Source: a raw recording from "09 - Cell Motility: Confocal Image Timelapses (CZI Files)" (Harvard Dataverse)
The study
Live cells carrying a constitutive red reporter were imaged hourly in hydrogels (3D culture inferred) to track motility. Three conditions (Control, Stiff, CondMed; inferred to mean untreated, gel stiffening, conditioned medium) each have three gels and three fields per gel, over four sessions. Species, cell type and gel composition are not stated.

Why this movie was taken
It is one routine field of the collection (Stiff, gel 3, field 3, first session), not chosen for an event. Left, grey: red reporter, maximum projection of 27 planes (nominal step 5.67 µm). Right: the same signal in red over brightfield (middle plane only), used by the authors to track gel drift. Confocal, 10x/0.30; each panel is the same 639 µm field, 1.07 µm/pixel. 11 frames, 1 h apart, labelled hours 2-12; what hour 0 marks and when stiffening occurred are unknown. Fluorescence is lightly smoothed, gamma 0.65, with the brightest parts saturated and contrast fixed. Drift is uncorrected: motion shared by the whole field is gel or stage drift, and cells may brighten or fade by changing depth. Lack of red does not prove lack of reporter. Large round brightfield outlines are unidentified.

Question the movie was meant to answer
Do the labelled cells change position or shape over these hours, beyond any drift of the whole field?

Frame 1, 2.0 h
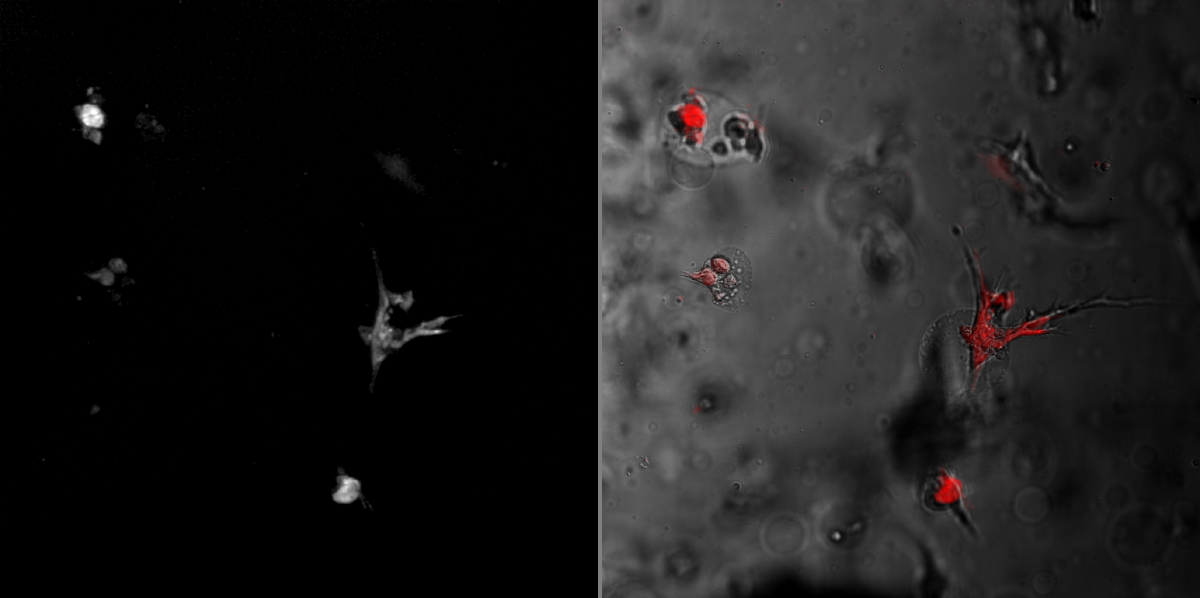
This system is a sparse population of living cells, apparently embedded in a hydrogel and carrying a constitutive red reporter, which reveals cell bodies and their larger processes but not signalling activity. In other 3D cultures, cells move by pushing out actin-rich protrusions, gripping the matrix and contracting with myosin. They also have to cut through, deform or squeeze past the surrounding polymer, so a stiffer gel can give firmer anchorage yet also confine them. This field from the Stiff condition asks whether cells move or remodel over hours, beyond drift of the whole gel.

At hour 2 the cells are already in different states. One branched cell, or a few cells in contact, has spread into the gel, with tapering arms spanning roughly 180 µm. One arm continues in brightfield as a thin process well past the detectable reporter, probably because so little cytoplasm lies there, although it could belong to another cell. Two compact, bright bodies look rounded, and the lower one sits beside a short process. A dimmer group of rounded bodies, one with a pointed extension, lies against a granular round outline whose identity is unknown; the granules might be debris from a dying cell. The spread shape shows that the gel permits extension, but one frame cannot show whether any cell is migrating.

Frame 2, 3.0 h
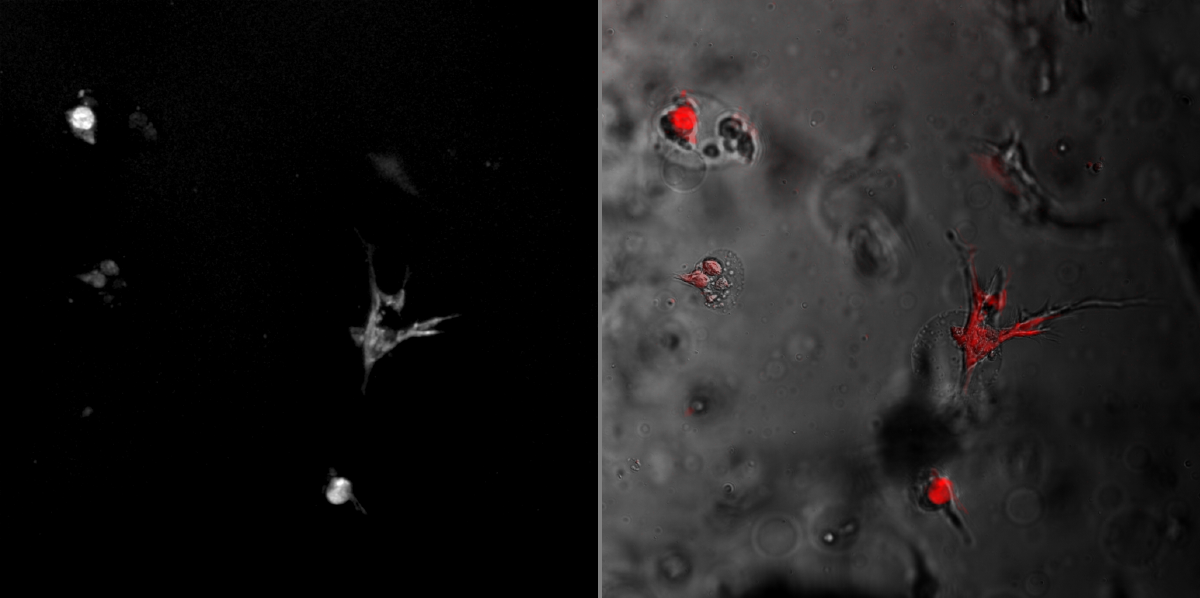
Over this hour the cells remodel in place rather than migrate. Labelled cells, unlabelled outlines and debris all shift together by roughly 8-10 µm, so that displacement is gel or stage drift. Spacing between cells is nearly unchanged.

The branched cell changes most. Its upper arm now carries reporter almost continuously toward a tip that brightfield, and a faint fleck of signal, already marked at hour 2. Cytoplasm has therefore probably moved into an existing process, although a small change in depth or focus could contribute. The short side branch beside that arm changes from a compact lump into a thinner, upward-pointing spur, probably through actin-driven protrusion with local contraction. The lower and right-hand arms largely keep their places, consistent with stable attachments.

The bright upper cell's lower lobe becomes more pointed, while the lower bright cell looks rounder but keeps its process. The dim group barely changes. Thus even non-translocating cells here can reshape.

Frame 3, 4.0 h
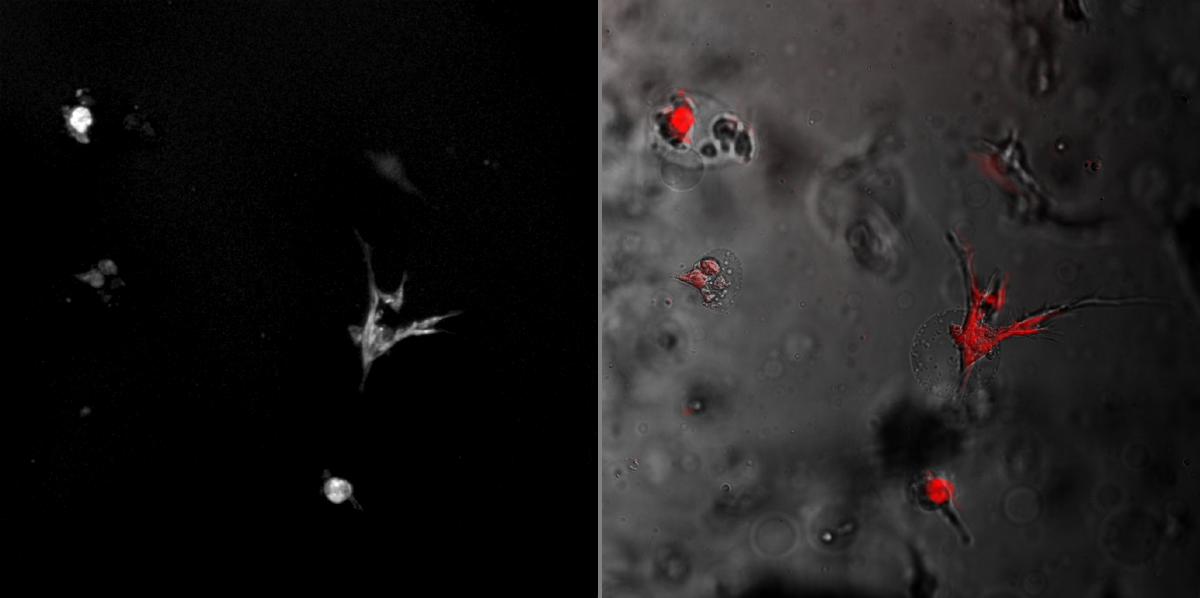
The branched cell keeps its footholds and pauses: neither its upper arm nor the brightfield process ahead of it advances clearly relative to neighbouring cells, and the right-hand arm and spur keep their reach to within several micrometres. Reporter looks stronger throughout the cell, but body, upper arm and right-hand arm all brighten by about a third, as does the separate faint cell nearby. A change in depth or imaging is therefore a better explanation than cytoplasm moving from body to arms; only the thin outermost part of the upper arm gains somewhat more. The granular sphere against this cell also comes into sharper brightfield focus, which fits a slight depth change. Stable adhesions probably hold the arms under tension.

The compact cells remodel without spreading: the upper one's pointed lower lobe becomes broader and blunter, so that point was not a lasting protrusion. The lower cell rounds further and looks more mottled inside, at nearly unchanged brightness, while its brightfield process persists. Cortical actin and myosin could drive such small changes. Shared drift is only about 2-3 µm, and no cell clearly travels beyond it.

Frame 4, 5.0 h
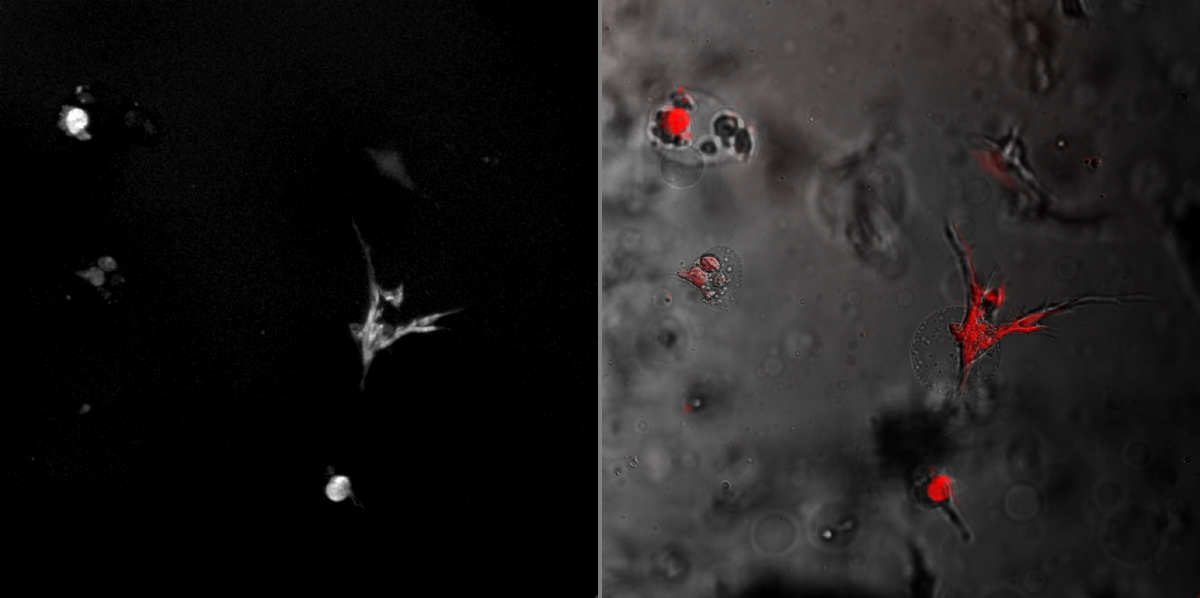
The branched cell begins to trade one protrusion for another. Its upper arm now really lengthens: both the reporter and the brightfield process ahead of it advance about 6-9 µm beyond the small shared drift. As the outer part of the arm stays slender, new actin-driven growth probably now adds to the cytoplasmic filling seen at hour 3. Meanwhile the neighbouring spur shortens by roughly 14 µm into a blunt lump, as if its grip failed and contraction pulled it back, so it was not a lasting attachment. The lower and right-hand arms hold, keeping the body in place.

The upper compact cell's bright body slides about 6 µm away from the small bodies just above it, which stay put, so this is a local shift inside its surrounding outline rather than drift. The lower compact cell looks smoother and only slightly brighter, without travelling, and the dim group is stable. An unlabelled, out-of-focus body above the branched cell changes from rounded to streaked and elongated while neighbouring objects keep their focus; it may be a reshaping cell.

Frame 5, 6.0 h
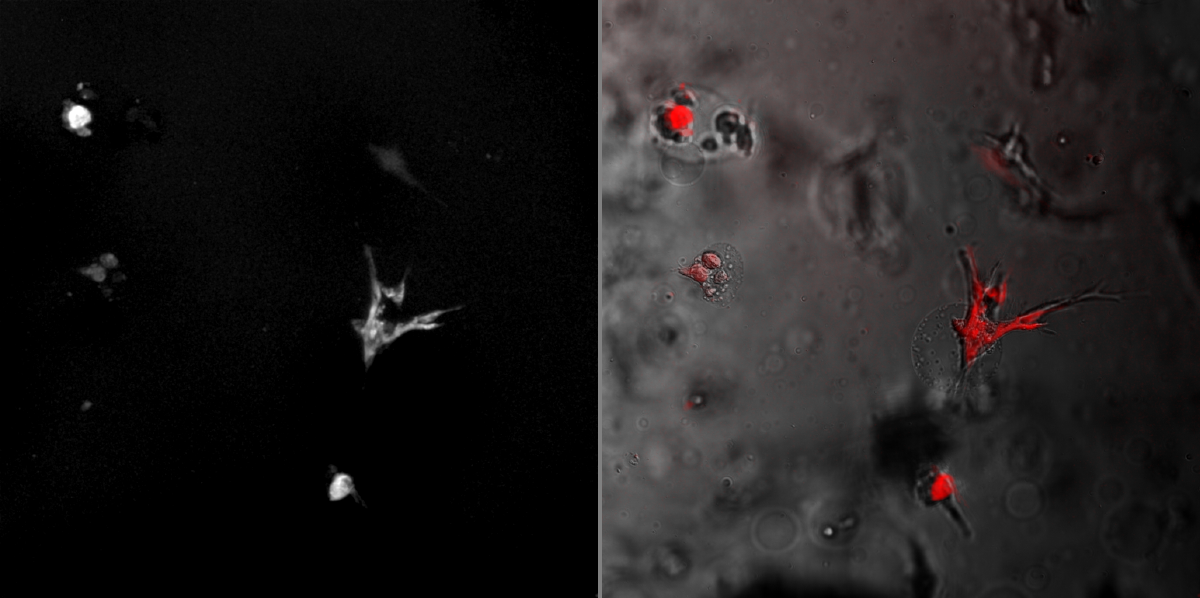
The branched cell loses grip on two sides and pulls in, the largest change so far. Relative to the small shared drift, its upper arm shortens by about 30 µm, undoing last hour's growth, and the lower arm's reporter tip withdraws by about 20 µm. Both the brightfield process and the reporter of the upper arm retreat, and the remaining stub holds more reporter than before, so this is genuine retraction rather than fading. Tip adhesions probably failed under myosin-driven tension. The small dark knob that has marked the upper arm's end since hour 2 now stands alone ahead of the shortened arm. A fleck of reporter moves with it, so it is probably a swollen piece of the cell left on the gel rather than bare debris. A faint speck also stays at the lower arm's former tip, and fine strands trail there, like retraction fibres in other cells.

The spur already regrows as a faint point, by roughly 13 µm. The right-hand arm's reporter tip holds and the cell body barely moves, so releasing two anchors has not yet produced migration. The lower compact cell turns from round to angular, while the upper one and the dim group stay put. The faint cell at upper right shows a longer thin tail, either growth or a depth change.

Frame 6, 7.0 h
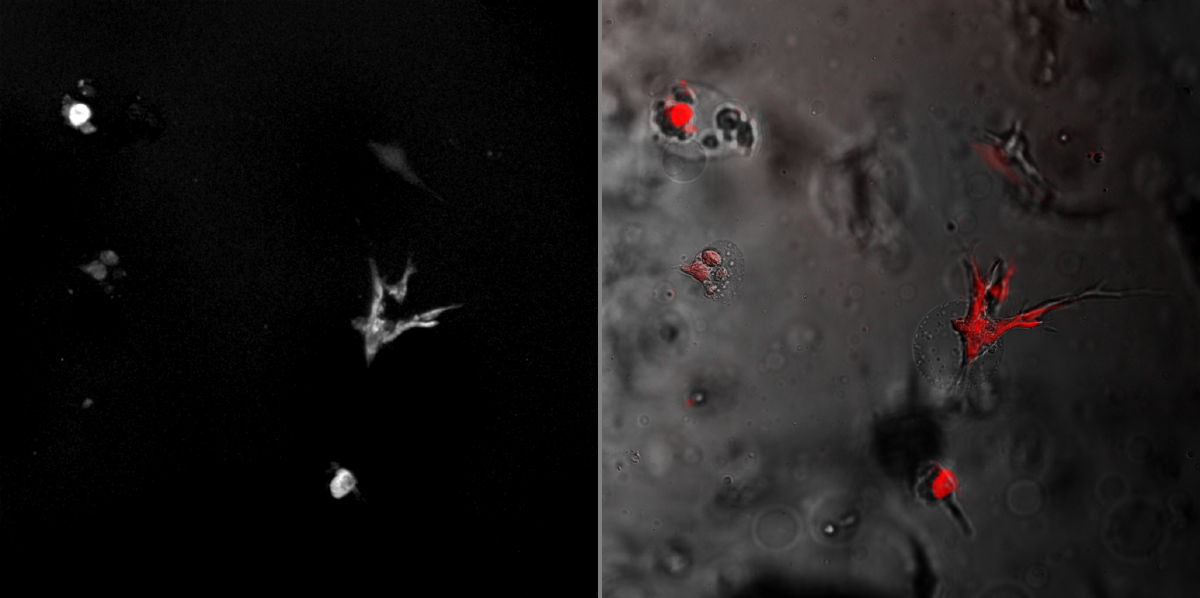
The branched cell's protrusions continue to trade places. Its upper arm withdraws by a further 15-18 µm relative to the small shared drift, slower than last hour. Meanwhile the neighbouring spur keeps growing, by about another 10 µm upward, fills with reporter and forks at its tip, fully reversing hour 5's shortening. Such alternation resembles the seesaw competition between arms described in endothelial cells on branched adhesive tracks (PMC12757058). Actin-driven growth in the spur could draw on membrane and cytoplasm released by the retracting arm, but such a transfer is a guess.

A faint thread of material runs above the withdrawn arm toward the dark knob and its fleck of reporter, so a retraction fibre may still tie this piece to the cell. The lower arm stops retracting and the right-hand reporter tip holds, while its faint brightfield process appears to reach further, through either growth or better focus. The cell body stays put, so these changes look like probing rather than migration.

The lower compact cell becomes smoother and more oval without travelling; the dim group is essentially unchanged.

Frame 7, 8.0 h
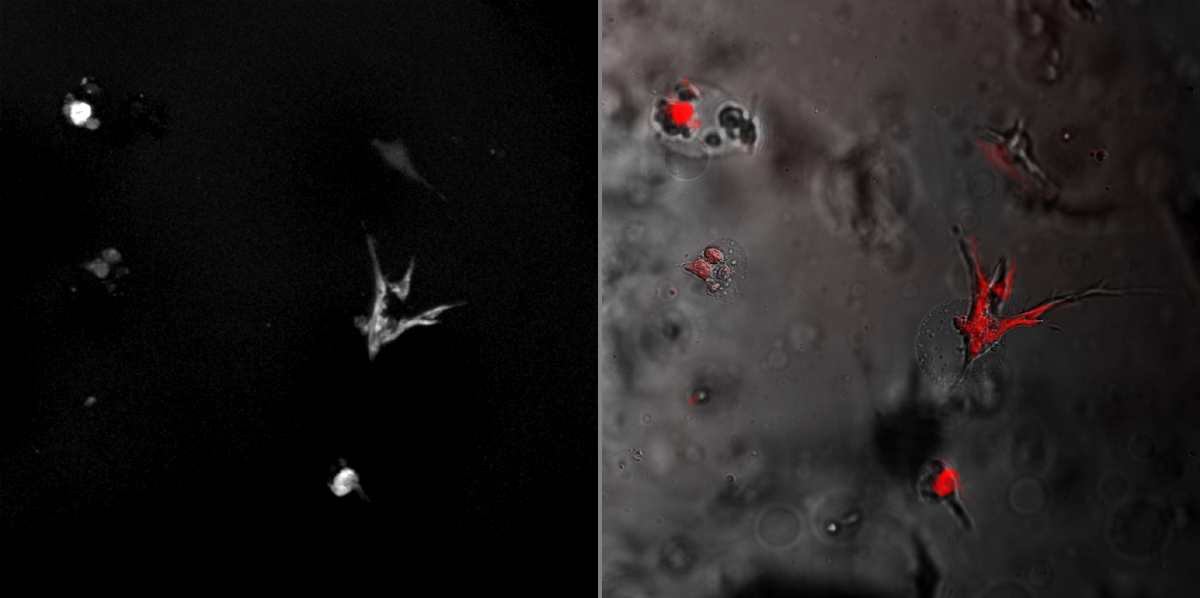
The branched cell reverses its retraction and sends the upper arm back along the path it had just left. Relative to the small shared drift, the continuous reporter tip advances by about 22-25 µm, recovering roughly half of the length lost over the previous two hours. The arm again points at the dark knob and its fleck of reporter and nearly touches them in brightfield. The knob itself has shifted about 5-6 µm toward the cell, while other specks in the gel keep their places, as if the arm or a strand tugged on it. This strengthens the idea that the knob is a piece of the cell still tethered to the arm. The cell probably re-extended by actin growth along that strand, by refilling it with cytoplasm, or both. A ready-made path through the gel could explain the speed.

The spur loses its forked end and becomes one slender point with little change in reach, and the right-hand arm holds. The lower arm withdraws only a few micrometres and the body stays put, so this is still reversible probing, not migration.

The lower compact cell looks lumpier, and its process shows reporter more clearly; the dim group is stable.

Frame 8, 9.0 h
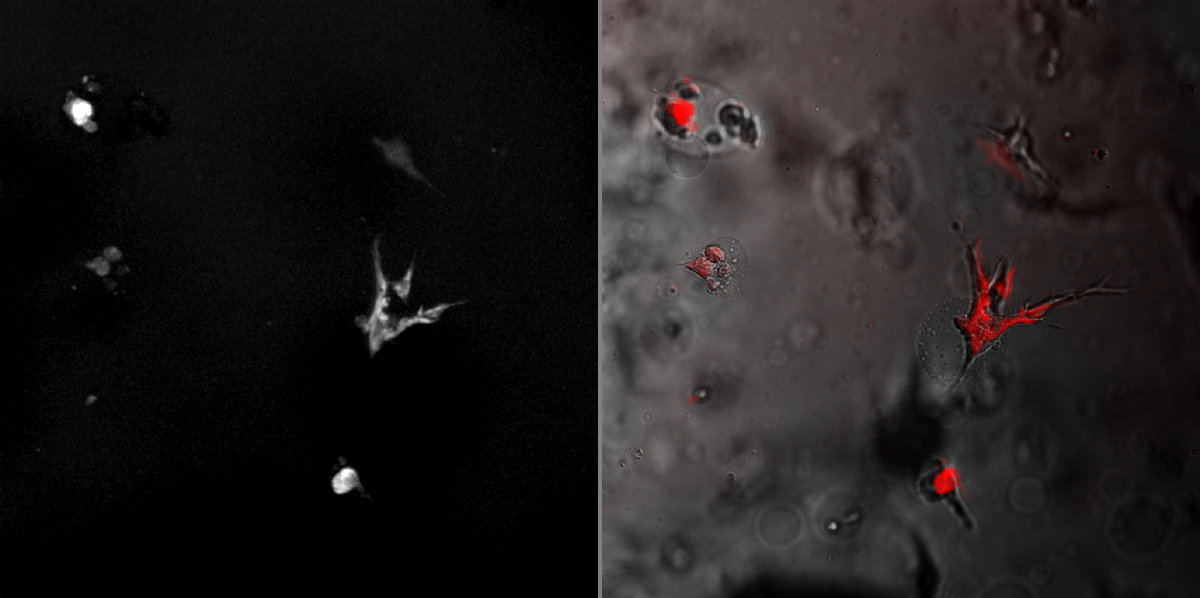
The branched cell loosens from the path it re-entered last hour. Beyond the 1-2 µm of shared drift, its upper arm draws back only about 5-9 µm, but its outer part swings about 8-9 µm sideways toward the spur, turning a bent arm into a straighter one. In brightfield the arm now stops short of the dark knob, which settles back by about 2 µm, as if released from a light pull. A weak tip attachment probably failed and cortical tension straightened the arm. The knob, with its fleck of reporter, remains a likely cell fragment, but it was not a lasting anchor.

The right-hand arm keeps its reporter tip, but its thinnest brightfield extension looks about 35 µm shorter, through withdrawal or loss of focus. Its lower prong blunts while a small nub appears on its upper side, suggesting local protrusion on a stable arm. The spur and lower tip change by only a few micrometres, and the body does not travel.

The lower compact cell smooths again without moving; the upper one and the dim group are stable.

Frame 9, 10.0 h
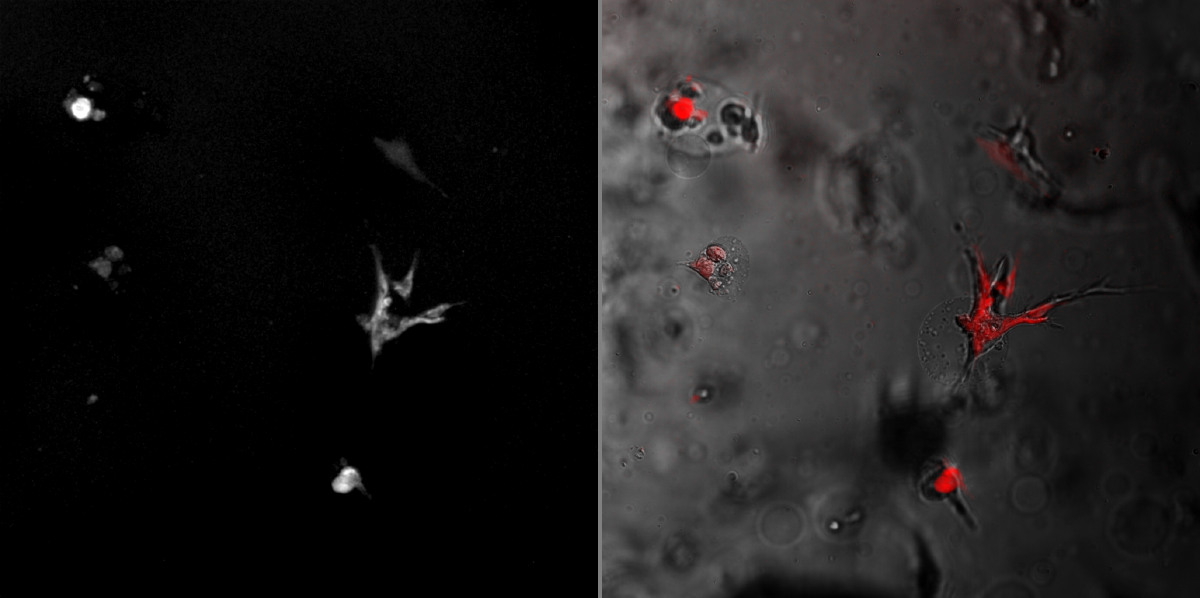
The most notable remodelling is now in the upper compact cell, whose dim side lobe moves about 12 µm, from below the bright body to beside it, while the body rounds up. The small bodies nearby follow only the 1-2 µm of shared drift, so this is local. The cell may have pulled in one bulge and pushed out another by cortical contraction, or an attached fragment or small neighbour may have rolled around it; an hourly interval cannot separate these.

The branched cell keeps probing without travelling. Its lower tip re-extends by about 12 µm as a fine taper, probably cytoplasm refilling the strand left since hour 6. Its upper arm shortens by a further 8-12 µm and its tip swings away from the spur, undoing last hour's swing. The right-hand arm's thinnest brightfield extension reappears, so its apparent shortening at hour 9 was probably loss of focus, though regrowth remains possible.

The lower compact cell looks lumpier again; the dim group holds.

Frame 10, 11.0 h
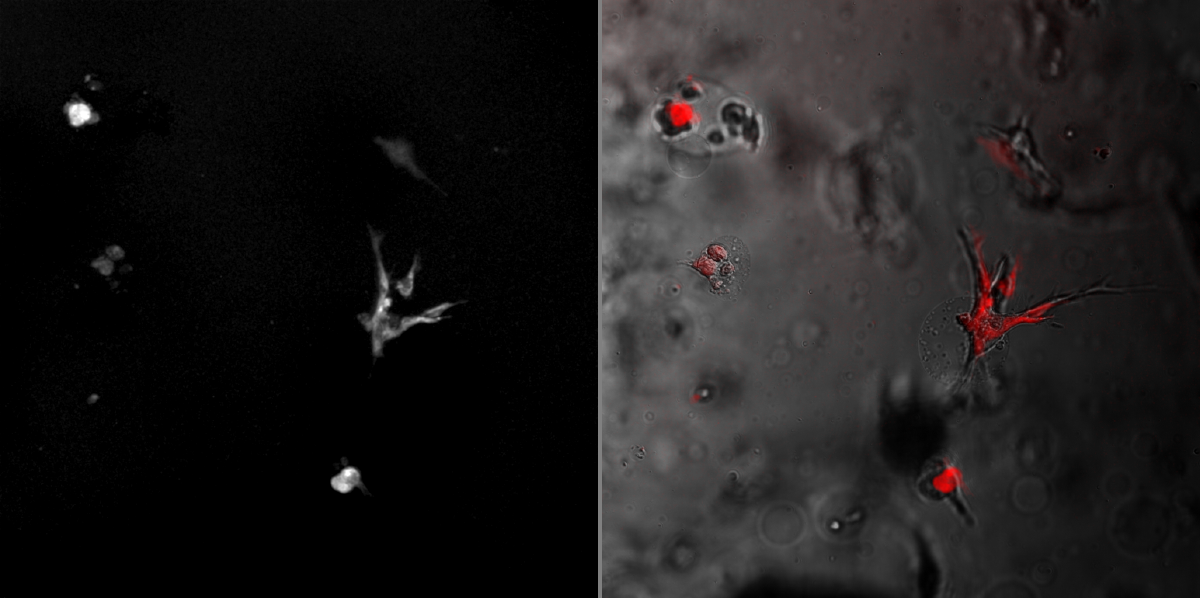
The branched cell's upper arm re-extends by about 22 µm beyond the 1-2 µm of shared drift, reversing the two previous retractions, and its tip splits into two points. One point reaches the place where the dark knob and its reporter fleck had waited since hour 6, and the knob can no longer be seen as a separate body: the arm's dark brightfield end now occupies that spot. The cell has probably rejoined or drawn in its own detached piece, although the arm could simply hide it. This second return to the same place strengthens the case for a persistent strand or channel that the cell can refill or regrow along.

The lower tip broadens into a blunt end without clearly withdrawing. A faint thread of reporter still runs ahead of it, with a speck close to where the arm's tip lay before hour 6, so the old strand seems to persist there too. The right-hand arm holds, as does the spur's reach.

The upper compact cell's bright body shifts about 7 µm relative to the small bodies above it and becomes angular, while the side lobe now lies closer against it. Local contraction could do this, but so could a fragment or neighbour resettling. The dim group is stable.

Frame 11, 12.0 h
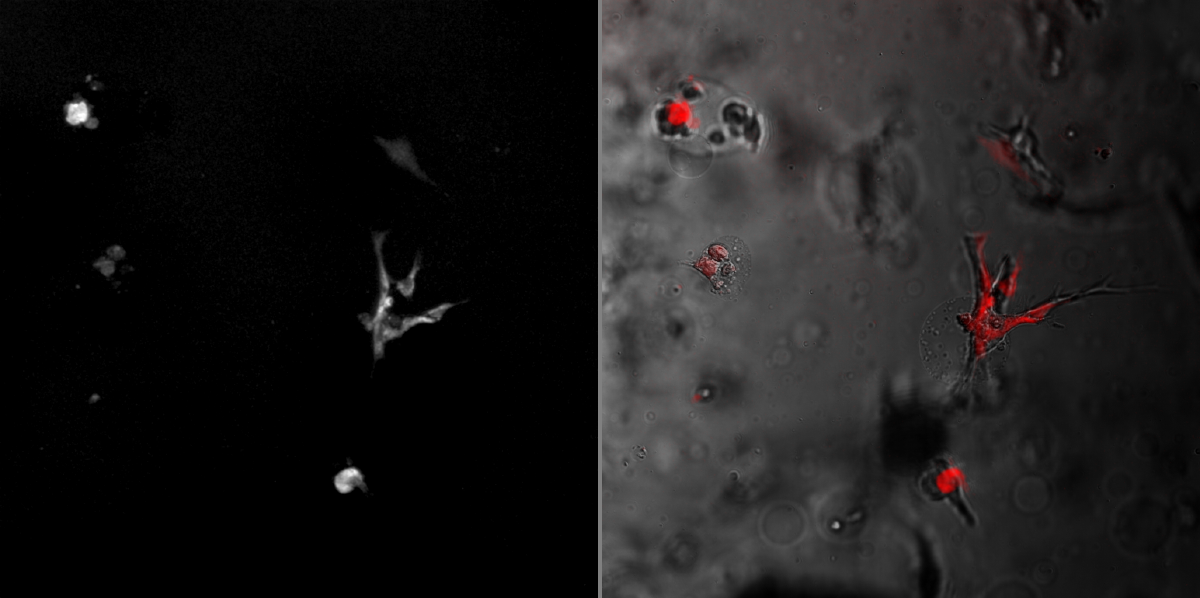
The branched cell now holds most of its regained upper arm instead of releasing it. With almost no shared drift, the arm's end draws back only about 5 µm, and its two points merge into a broad, blunt fan about 20 µm across. The gap between them probably filled by actin-driven spreading, giving the tip a wider contact with the gel, but adhesions are not visible. No dark knob or reporter fleck remains ahead of the fan, although both had marked that place for hours. The cell has therefore probably taken this piece back, though detachment or loss of focus is possible. The right-hand arm keeps its reach, while its lower prong shortens by roughly 10 µm. The spur and lower tip are nearly unchanged.

The lower compact cell draws in its side lobe and becomes a smoother mass without travelling. The upper compact cell turns blockier and more uneven inside, and its side lobe slips back below it by several micrometres, so last hour's close contact did not last. The dim group is stable.

Overall, the movie shows repeated extension, retraction and reshaping without sustained migration. Stable anchorage, confinement by the gel or weak polarity could explain this; one Stiff field cannot show that stiffness caused it.

